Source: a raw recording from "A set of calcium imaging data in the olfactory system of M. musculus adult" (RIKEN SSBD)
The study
In vivo two-photon GCaMP imaging of the adult mouse olfactory system (sensory neurons, their axon terminals in glomeruli, and mitral/tufted cells), comparing activity during nasal airflow and during odors at several dilutions.

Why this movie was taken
It is one trial of a concentration series that also has blank (no odor) trials and a second odor, 'Hex', at several dilutions. The mouse is living and tracheotomized, with artificial sniffing, one cycle per 0.6 s (inferred). Mitral/tufted cells express GCaMP3 (brighter when calcium rises); that these are dendrites in glomeruli is inferred. Odor: butyric acid 1:300, inferred from the file label. Stimulus times are not recorded; onset near 55 s is inferred from other signals in the series, and the offset is unknown. Both panels show the same 509 x 24 µm strip, 0.66 µm per pixel. Top: fluorescence in gray. Bottom: dF/F against the mean of 48-53 s (black no change, red +30%, yellow +80%, white +150% or more, blue -25%, cyan -50%), blurred by 4 µm. 207 frames, 0.106 s apart, each the mean of 3 scans, cover 48.0 to 69.8 s of a 73 s recording. There is no motion or bleaching correction, so drift can mimic change. The narrow strip hides whole glomeruli.

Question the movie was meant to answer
Does calcium in the strip change during the trial, and if so where, when and in which direction?

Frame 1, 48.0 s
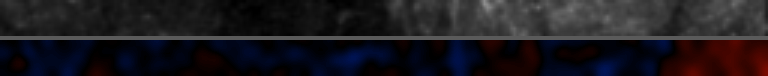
The strip probably crosses dendritic tufts of mitral and tufted cells, the olfactory bulb's output neurons, in the glomerular layer. In mouse, each glomerulus collects axons from sensory neurons that share one odorant receptor. Their glutamate depolarises the tufts, calcium enters through voltage-gated channels and NMDA receptors, and GCaMP3 brightens, while local interneurons can suppress tufts in the same or neighbouring glomeruli. Because the tracheotomy separates nasal airflow from breathing, artificial sniffs of 0.6 s set the input rhythm, and airflow alone can excite some sensory neurons. The trial asks which tufts butyric acid excites or inhibits beyond this airflow drive.

The tissue is now in its pre-odor state, about 7 s before the inferred onset. GCaMP3 is uneven along the strip, with a dim stretch beside brighter, finely textured neuropil, which probably reflects tuft density, expression and resting calcium together. Most of the neuropil lies close to its baseline mean, in small weak patches of either sign. The exception is a terminal stretch about 70 µm long, moderately above baseline and beginning near a dark gap in the neuropil. Its glomerulus-like size and sharp border suggest one unit's tufts sharing spontaneous or sniff-driven calcium, though a single frame cannot exclude tissue drift.

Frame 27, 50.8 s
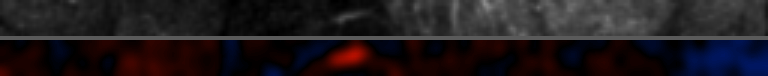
The tufts are fluctuating with the artificial sniffs, several seconds before the inferred odor onset. The terminal stretch that stood out earlier was in a passing phase: it falls below baseline by 49.0 s, recovers by 49.8 s and is low again at 50.8 s. Its swings reach only about 5-10% either way and repeat every 0.6 s. The neighbouring bright neuropil peaks roughly half a cycle apart from it, and the changes meet at the dark gap between them. Separate glomeruli therefore probably receive airflow-driven input at different delays, or local inhibition shifts their timing. The regular period, and the same opposite timing in a blank trial of this series, make noise unlikely, and whole-tissue movement explains opposite signs poorly.

Separately, a thin process about 25 µm long in the dim stretch brightens by 50.3 s and peaks at about 25% above baseline at 50.5-50.8 s. It brightens in place, so spontaneous calcium entry in one dendrite is more likely than movement.

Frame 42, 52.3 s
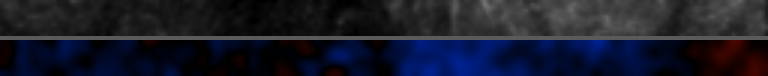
The tufts are still following the artificial sniffs, with no sustained response before the inferred odor onset. The terminal stretch is low at 50.8, 51.3 and 52.0 s and higher around 51.0, 51.6 and 52.3 s, which fits the 0.6 s cycle. The neighbouring half of the bright neuropil usually moves the opposite way, while its other half can differ from it, as at 51.0 s, so more than one glomerulus probably contributes.

By 52.3 s nearly all the bright neuropil has dropped, by about 10% in the half bordering the dim stretch and 5-6% in the half beside the dark gap. The dip comes when the sniff rhythm predicts a trough and its fine texture stays as sharp as before, so a deep pause between sniff inputs is more likely than a shift of focus.

The thin process fades to near baseline by 51.3 s and slightly below it by 52.0 s. That pace suits calcium clearance and GCaMP3 unbinding after a brief dendritic transient.

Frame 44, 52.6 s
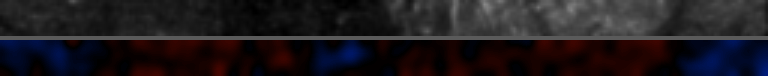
The tufts are completing another sniff-paced swing, still before the inferred odor onset. The bright neuropil climbs from its trough to about 3-4% above baseline by 52.6 s, while the terminal stretch beyond the dark gap falls to about 5% below it, repeating their opposite phases. The recovery is staggered: the half beside the gap is near baseline at 52.4 s, when the half bordering the dim stretch is still low. This fits glomeruli receiving airflow-driven input at different delays.

A rise within 0.2-0.3 s is plausible for calcium entry reported by GCaMP3. Part of the dim stretch also rises slightly by 52.6 s, as it does in other sniffs, and the tissue shows no measurable loss and return of focus, so refocusing is an unlikely cause. The quick rebound makes the dip transient, not sustained inhibition. The area around the earlier thin process stays slightly low, without a new transient.

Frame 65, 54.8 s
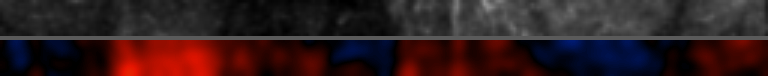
A set of tufts in the dim stretch has begun a strong calcium rise, probably the first sign of butyric acid input. About 70 µm of this neuropil stays near its baseline through 54.0 s, is only slightly raised at 54.3 s along with most of the dim stretch, and reaches about 20-25% above baseline by 54.8 s, already more than twice its largest pre-odor sniff peak. Its abrupt edge on the side away from the bright neuropil and its glomerulus-like length fit tufts sharing one receptor's input. Neighbouring tissue changes much less, and fine texture holds, so movement is an unlikely cause. The timing matches the inferred onset near 55 s, but one strong sniff response or spontaneous burst remains possible until later sniffs are seen.

The other tufts keep their sniff-paced swings. At 53.7 s the half of the bright neuropil beside the dark gap rises alone, to about 10%, strengthening the case that it is a separate glomerulus. Its dip at 54.8 s resembles earlier troughs, so it is not evidence of odor-evoked inhibition.

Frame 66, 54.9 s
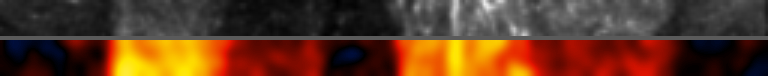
Butyric acid is now probably driving at least two separate groups of tufts. In about 0.1 s the first group climbs from 20-25% to 60-80% above baseline. About 90 µm of the bright neuropil, the half bordering the dim stretch, jumps from weakly raised to 45-80%. Its processes brighten in place with their texture intact, and both groups keep abrupt outer edges, so calcium entry explains this better than movement.

Such steep rises suggest near-synchronous sensory input within one sniff; in other work, glutamate spillover and gap junctions among sister cells amplify such input. The second group's lag of about one frame may reflect a weaker or later receptor response.

The half beside the dark gap rebounds from its dip to about 20%, and tissue next to the first group rises to about 15%; weak activation, sniff timing or out-of-focus light could contribute. The terminal stretch stays near baseline, within its usual swings, so the response is selective, without clear inhibition.

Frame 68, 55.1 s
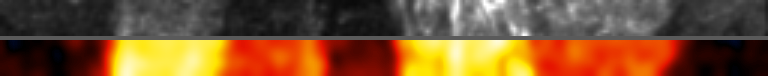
Butyric acid input has now probably recruited four neighbouring groups of tufts, with different strengths and timing. The two leading groups climb to about 90-130% above baseline by 55.0 s and then nearly level off, so calcium entry may be nearing its peak for this sniff, with GCaMP3's slow kinetics smoothing the turn.

The half beside the dark gap reaches about 40-50%, well beyond its earlier sniff swings, and stops sharply at the gap. This now favours a real, weaker response over sniff timing alone. The roughly 65 µm next to the first group also reaches 40-50% and is still rising at 55.1 s while its neighbour levels off. Its strongest rise lies partly at its far edge, which spillover light from the first group would not predict, so a separate, later glomerulus is likely.

The dim tissue before the second group rises only weakly, perhaps from out-of-focus light. The terminal stretch stays near baseline, so the drive remains selective.

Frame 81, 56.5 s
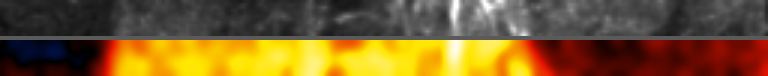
Butyric acid is probably still driving these tufts through two further sniffs, so a single strong sniff no longer explains the response. The first group swings between about 70 and 115% above baseline, dipping at 55.8 and 56.5 s, just when the neighbouring 65 µm peaks at 70-85%. These opposite phases confirm separate units, with the neighbour driven later in the sniff, perhaps by a slower receptor response.

The dim tissue before the second group is newly recruited: from about 15%, it climbs in sniff-paced steps, to about 65% at 55.7 s and 80-100% by 56.2 s. Its thin process leads slightly and its outline holds, so calcium entry there replaces my earlier out-of-focus light explanation. The stepwise build-up suggests input summating across sniffs.

The half beside the gap keeps a clear sniff rhythm, but its peaks fall from about 45% to 38% and then 29%, so its drive may be weakening through adaptation or local inhibition. The terminal stretch now joins in: it rises to about 24% at 55.7-55.8 s and again at 56.4 s, with a dip to 8% between. Both peaks keep its own sniff phase and are twice its largest pre-odor swing, so odor probably strengthens its airflow-timed input. Tissue beyond the first group stays at baseline.

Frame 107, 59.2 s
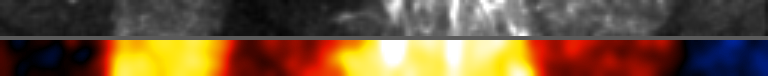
The odor-driven tufts are now diverging: some keep their calcium high while others lose their response. The 65 µm next to the first group falls from about 85% at 56.5 s to about 35% at 57.4 s and 10-15% by 58.3 s, with only weak sniff peaks afterwards. The first and second groups keep cycling with every sniff, roughly between 55 and 100% and between 70 and 120%, and their peaks decline only slightly, so odor probably still arrives. The lost response therefore suggests adaptation or local inhibition of that unit, with the roughly 1 s fall also reflecting calcium clearance and GCaMP3 kinetics.

The dim tissue holding the thin process splits: its side toward the fading unit declines, while its other side stays high. A process at the second group's edge exceeds 150% from about 57.2 s.

The terminal stretch turns from brief excitation to suppression. It drops below baseline by 57.3 s, settles 6-8% low and loses nearly all of its sniff swing, which drift would not do. The same stretch is suppressed at this stage in the Hex trials but not in a blank trial, so the effect is probably odor-evoked. In other work, such suppression usually mirrors reduced glutamate input rather than direct inhibition of the output cells [PMC8059884], so weaker sensory release is as plausible here as lateral inhibition.

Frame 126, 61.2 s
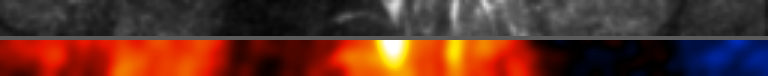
The odor-driven tufts are losing calcium together, perhaps because butyric acid is ending. The first group and much of the second swing with the sniffs, dipping near 59.5, 60.1 and 60.7-60.8 s. Their next peaks, at 60.9-61.0 s, reach only about 70-75%, against roughly 85 and 110% one cycle earlier. They then fall to about 40% and 40-70% above baseline by 61.2 s. The half beside the dark gap has also dwindled, to peaks near 10% and troughs at baseline. The shared timing suggests reduced sensory input, but a deep sniff trough remains possible. The process at the second group's edge stays near or above 150%, so its calcium is sustained or clears more slowly.

As these units fall, the tissue beyond the first group rises abruptly from about 5% at 60.9 s to about 25%, and 30% in places, by 61.1-61.2 s. Borders elsewhere hold, so calcium entry is more likely than movement. This could be an off response through release from inhibition, or a delayed excitation; later sniffs must decide.

The terminal stretch stays about 10% below baseline, still without a sniff swing, consistent with ongoing suppression rather than drift.

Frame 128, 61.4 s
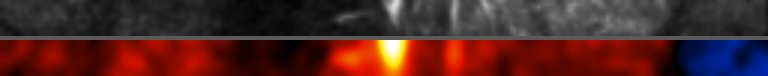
The odor-driven tufts keep losing calcium, which strengthens the idea that butyric acid input is ending. The first group falls steadily from about 40% to 20% above baseline, and most of the second group from 40-60% to about 15-30%. Their troughs at 60.7-60.8 s predict another at about 61.3-61.4 s, so a low point was due, but both groups are already far below any earlier trough of the response. The smooth fall fits calcium clearance and GCaMP3 unbinding with little new input, though a late sniff could still reverse it.

The half beside the dark gap does the opposite: it stays near baseline through 61.3 s, then rises to about 15% across its length within one frame, stopping at the gap. This keeps its own sniff rhythm, so airflow drive probably persists there.

The tissue beyond the first group is already back to about 12-17%, so its jump was brief and weakens the case for a sustained off response. The edge process stays at about 150% at its core, and the terminal stretch remains below baseline.

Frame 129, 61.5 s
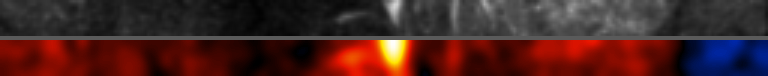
The first group and most of the second are still losing calcium, and the rebound due about now in their sniff rhythm has not appeared. They partly recovered at 60.9-61.0 s after the trough at 60.7-60.8 s, so an effective sniff should have lifted them by about 61.5 s. Instead the first group slips to about 10-15%, and much of the second to roughly 5-15%, close to baseline. One narrow process in the second group drops from about 35% to 20% without moving, which fits calcium clearance more than a focal shift. Butyric acid input has therefore probably stopped or become very weak here, although adaptation remains possible.

The half beside the dark gap holds a rise of about 20%, so airflow probably still drives it and sniffing itself has not stopped. The tissue around the thin process stays near 30%, and the edge process remains close to 150% at its core, so calcium persists there through slower clearance or continued entry. The terminal stretch stays below baseline.

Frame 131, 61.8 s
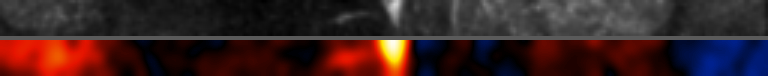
The tufts beyond the first group are rising again, about one sniff cycle after their jump at 61.1-61.2 s. They climb from roughly 15% above baseline at 61.5 s to 25-30%, and nearly 40% at their centre, by 61.8 s, over about 70 µm and with a fairly sharp edge where the first group begins. This repeat weakens my 61.4 s reading of one brief jump and suggests sniff-paced calcium entry that emerges as butyric acid drive fades. The same stretch rises similarly at this time in a Hex trial at the same dilution and much less in a blank trial, which links it to the end of odor. Release from lateral inhibition could let airflow excite this unit again, and offset responses are known in neurons around glomeruli [PMC3578271], but a delayed odor response is also possible.

The first group and most of the second keep sinking to about baseline, with small patches slightly below it, consistent with clearance after their odor input has largely ended. The half beside the dark gap falls back to 5-10% between sniffs. Calcium persists in the edge process and around the thin process, and the terminal stretch stays low.

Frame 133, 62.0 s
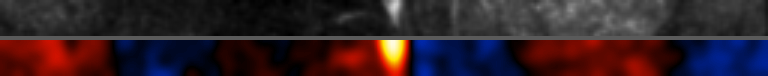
The first and second groups are passing from clearance into a small undershoot, now that their odor drive has probably ended. The first group slips from about baseline to roughly 5% below it, and most of the second group to 5-10% below by 61.9-62.0 s. Receptor fatigue or lingering local inhibition could leave airflow less able to excite these tufts than before odor. An ordinary sniff trough would look similar, so later cycles must show whether it lasts.

Sniff drive itself persists: the half beside the dark gap dips to about 3% at 61.9 s and climbs back to 10-15% by 62.0 s, starting its next sniff peak. This opposite change also argues against uniform dimming as the cause of the undershoot. The tufts beyond the first group fall from 25-30% to about 12-20%, so their second rise is also short and fits sniff-paced input better than a sustained off response. The edge process has started to fall, to about 140% at its core, while the terminal stretch stays low.

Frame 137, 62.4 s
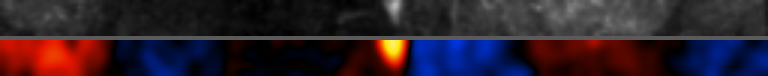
Airflow drives some tufts more strongly than before odor as the last odor-evoked calcium clears. The half beside the dark gap peaks at 20-25% at 62.2 s and drops to roughly 10% by 62.4 s. That peak is at least twice its pre-odor swings, and the Hex trials show a still larger one here, against much smaller swings in a blank trial, so a rebound at odor offset is likely. The tufts beyond the first group dip at 62.1 s, then climb to about 25%, with 35% at their centre, by 62.4 s. This is their third rise at about 0.6 s spacing, so sniff-locked excitation is now the stronger reading, arriving about 0.2 s later than beside the gap. Whether release from inhibition restored it remains a guess.

The second group stays 10-15% below baseline through most of a sniff cycle, even deepening while its neighbour peaks. A persistent undershoot therefore becomes likelier there than a simple trough, from receptor fatigue or local inhibition. The first group is less certain, returning close to baseline at 62.1-62.2 s before slipping again.

Calcium around the thin process falls to near baseline, and the edge process's core drops quickly, from about 140% to 105%, consistent with slow clearance. The terminal stretch stays low.

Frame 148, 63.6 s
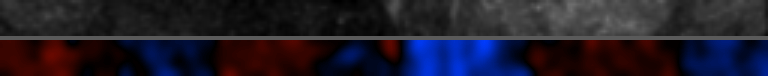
The second group of tufts is in a lasting calcium undershoot after odor. It deepens to about 15% below baseline, and 20% in its processes, across two sniff cycles, so an ordinary trough no longer explains it. Its sniff swing is also almost gone, while the half beside the dark gap still peaks at 15-18% at 62.7 and 63.4 s. Airflow therefore persists but barely engages the second group. Drift could deepen the dip but would not remove the swing. Receptor fatigue is a natural candidate, since habituation after longer odor exposure in other work lies mostly in the sensory neurons [PMC4585128]; local inhibition is another. The first group's undershoot is shallower and weakens briefly at 63.3 s.

The tufts beyond the first group fall to about 6% by 62.7 s and make only weak rises near 63.0 and 63.5 s, to roughly 10%. Their fading peaks favour a temporary post-odor rebound over my earlier idea of simply restored airflow drive, though a delayed odor response remains possible.

Calcium in the edge process falls smoothly from roughly 100% to 10%, halving in about 0.5 s while its outline holds. This fits clearance and GCaMP3 unbinding once entry ends. The terminal stretch stays low.

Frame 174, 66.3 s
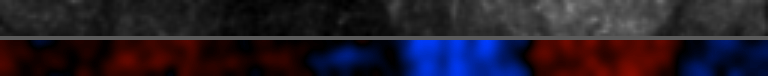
The tufts are settling back to airflow drive at different rates, with the second group still held down. It stays about 16% below baseline in the same pattern over roughly four sniff cycles, with almost no swing of its own, while the half beside the dark gap cycles between baseline and about 10%. This suggests lasting receptor fatigue or local inhibition there; slow drift could imitate a steady deficit but not the missing swing.

The first group instead loses its undershoot: it hovers around baseline from 64.0 s and is weakly raised, by about 5%, at 65.8-66.3 s. Its suppression was therefore shorter, so recovery probably differs between glomeruli.

The tufts beyond the first group fall to baseline by 64.3 s, then rise again to about 10% at 65.4 and 65.9 s. Their earlier fading was thus not final, and sniff-locked excitation probably persists at reduced strength. The 65 µm unit also makes a single weak rise, to about 10%, near 65.4 s.

The edge process finishes clearing by about 64.1 s. The terminal stretch regains its sniff peaks from 64.7 s and nears baseline at 65.4-66.0 s before dipping again by 66.3 s, so its suppression is easing.

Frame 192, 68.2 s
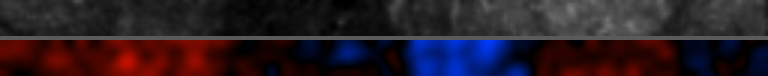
The tufts are back under airflow drive, but the odor has left them with different excitability. The first group goes beyond recovery, reaching about 12% above baseline, and nearly 20% in places, and it stays raised at its sniff troughs. Its swing is still less than half its pre-odor size, so this looks like raised steady calcium more than stronger airflow drive. Rebound excitation or eased inhibition could cause it, but slow wandering in a blank trial reaches about 8%, so spontaneous change or drift could account for much of it. The tufts beyond it swing between baseline and about 10%, peaking at 67.1, 67.7 and 68.2 s, 0.1-0.2 s after the half beside the dark gap.

The terminal stretch moves the opposite way and now straddles baseline with a swing as large as before odor, restoring its pre-odor phase relation. Its suppression has therefore largely lifted.

The second group stays about 15% below baseline with almost no sniff swing, while units on both sides keep some rhythm. Airflow thus seems to reach the nose but barely engage these tufts, consistent with receptor fatigue or lasting inhibition. A slow focal change could add to the deficit, although its processes keep their positions.

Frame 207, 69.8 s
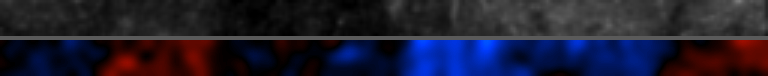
The tufts end the recording with a lasting after-effect of odor under continuing airflow drive. The second group stays about 15% below baseline with almost no swing, now for some seven seconds, consistent with receptor fatigue or lasting inhibition; slow drift could change its level but would not silence its rhythm. The first group stops climbing and eases from about 13% to 6-11% above baseline, with a weak swing, so its extra calcium has levelled off.

The half beside the dark gap peaks at 68.1, 68.8 and 69.3 s, and the terminal stretch moves oppositely, so sniff timing again separates these units. The last trough is deeper: by 69.8 s the half beside the gap is about 10% low, when another rise was nearly due, while the terminal stretch is about 8% high. A late sniff or brief focal shift could contribute, since fine texture softens slightly, and the movie ends before any rebound.

The tufts beyond the first group fall from about 8% to near or slightly below baseline. They still make a small peak of about 3% at 69.5 s, about 0.2 s after the half beside the gap, so they keep their sniff timing while their post-odor excitation fades.

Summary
Mitral and tufted cells receive odor and airflow input from sensory axons in glomeruli, and GCaMP3 reports the resulting calcium in what are probably their dendritic tufts. Before odor (48-54 s), these tufts show sniff-paced swings of about 5-10%, with the terminal stretch opposite in phase to the bright neuropil beside it. From 54.8-54.9 s, two groups rise steeply, reaching about 80-125% above baseline by 55.0-55.1 s, and keep cycling with each sniff until about 61 s. Their neighbours respond more weakly or later: the half beside the dark gap at about 55 s, the 65 µm beside the first group by 55.1 s, and the dim tissue with the thin process by 56.2 s. The terminal stretch is excited for two sniffs, to about 24% at 55.7 and 56.4 s, then is suppressed with its sniff swing nearly abolished. The 65 µm unit loses most of its response by 58.3 s while others persist, so adaptation or local inhibition probably differs between units. Most remaining calcium clears at about 61-62 s, probably as odor input ends. The second group then stays about 15% below baseline to 69.8 s with almost no swing, while the first recovers and ends about 10% above it.

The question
The movie answers most of it: calcium clearly changes, and a blank trial of the series shows only sniff swings and slow wandering, up to about 20% at the peaks, so odor is the likely cause although valve times are not recorded. The strongest change is an increase in two separate groups from 54.8-54.9 s, with weaker or later increases in their neighbours; the 54.9 s frame shows this selectivity. Sharp, stable borders and preserved texture make movement an unlikely cause. After the fall at about 61 s, the tufts beyond the first group and the half beside the gap rebound, to roughly 20-30% at their sniff peaks. Decreases are smaller: the terminal stretch is low from about 57.3 s until roughly 66 s (61.2 s frame), and the second group from about 62 s (62.4 and 69.8 s frames). Drift could alter their depth but not remove their sniff swing, and the terminal decrease recurs in the Hex trials but not in the blank. Repeats and recorded valve times are still needed.

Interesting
1. Two similarly excited groups end differently: the second about 15% below baseline with its sniff swing almost gone, the first about 10% above with its swing more than halved. This could mean receptor fatigue, unit-specific inhibition or rebound. I am fairly sure of the second group's lost swing and low level, less sure of the first group's rise, since the blank trial wanders by up to about 8%, and unsure of the cause. In other work, suppression of mitral and tufted calcium usually follows reduced glutamate input [PMC8059884], so imaging the sensory terminals or glutamate, with repeats, would be the first test, then local GABA receptor block.

2. The tufts beyond the first group, near baseline during most of the odor response, rise at 61.1, 61.8 and 62.4 s as the first group's calcium falls, and the half beside the gap peaks at 22% at 62.2 s. Rises at the same time appear in Hex trials and are much smaller in the blank, which favours a sniff-locked offset response, perhaps by release from lateral inhibition, over a slow response to butyric acid alone. My confidence is fairly high for the timing and low for the mechanism. Varying odor duration and silencing periglomerular or short-axon cells would help.

3. A process at the second group's edge exceeds 150% from about 57.2 s and outlasts its neighbours: its core stays near 150% until 61.5 s, then falls to baseline by about 64.1 s. It could have prolonged calcium entry, slower clearance or indicator saturation. I am fairly sure it persists, but not why. Tracing it to its cell, with voltage or lower-affinity calcium imaging, could distinguish these.

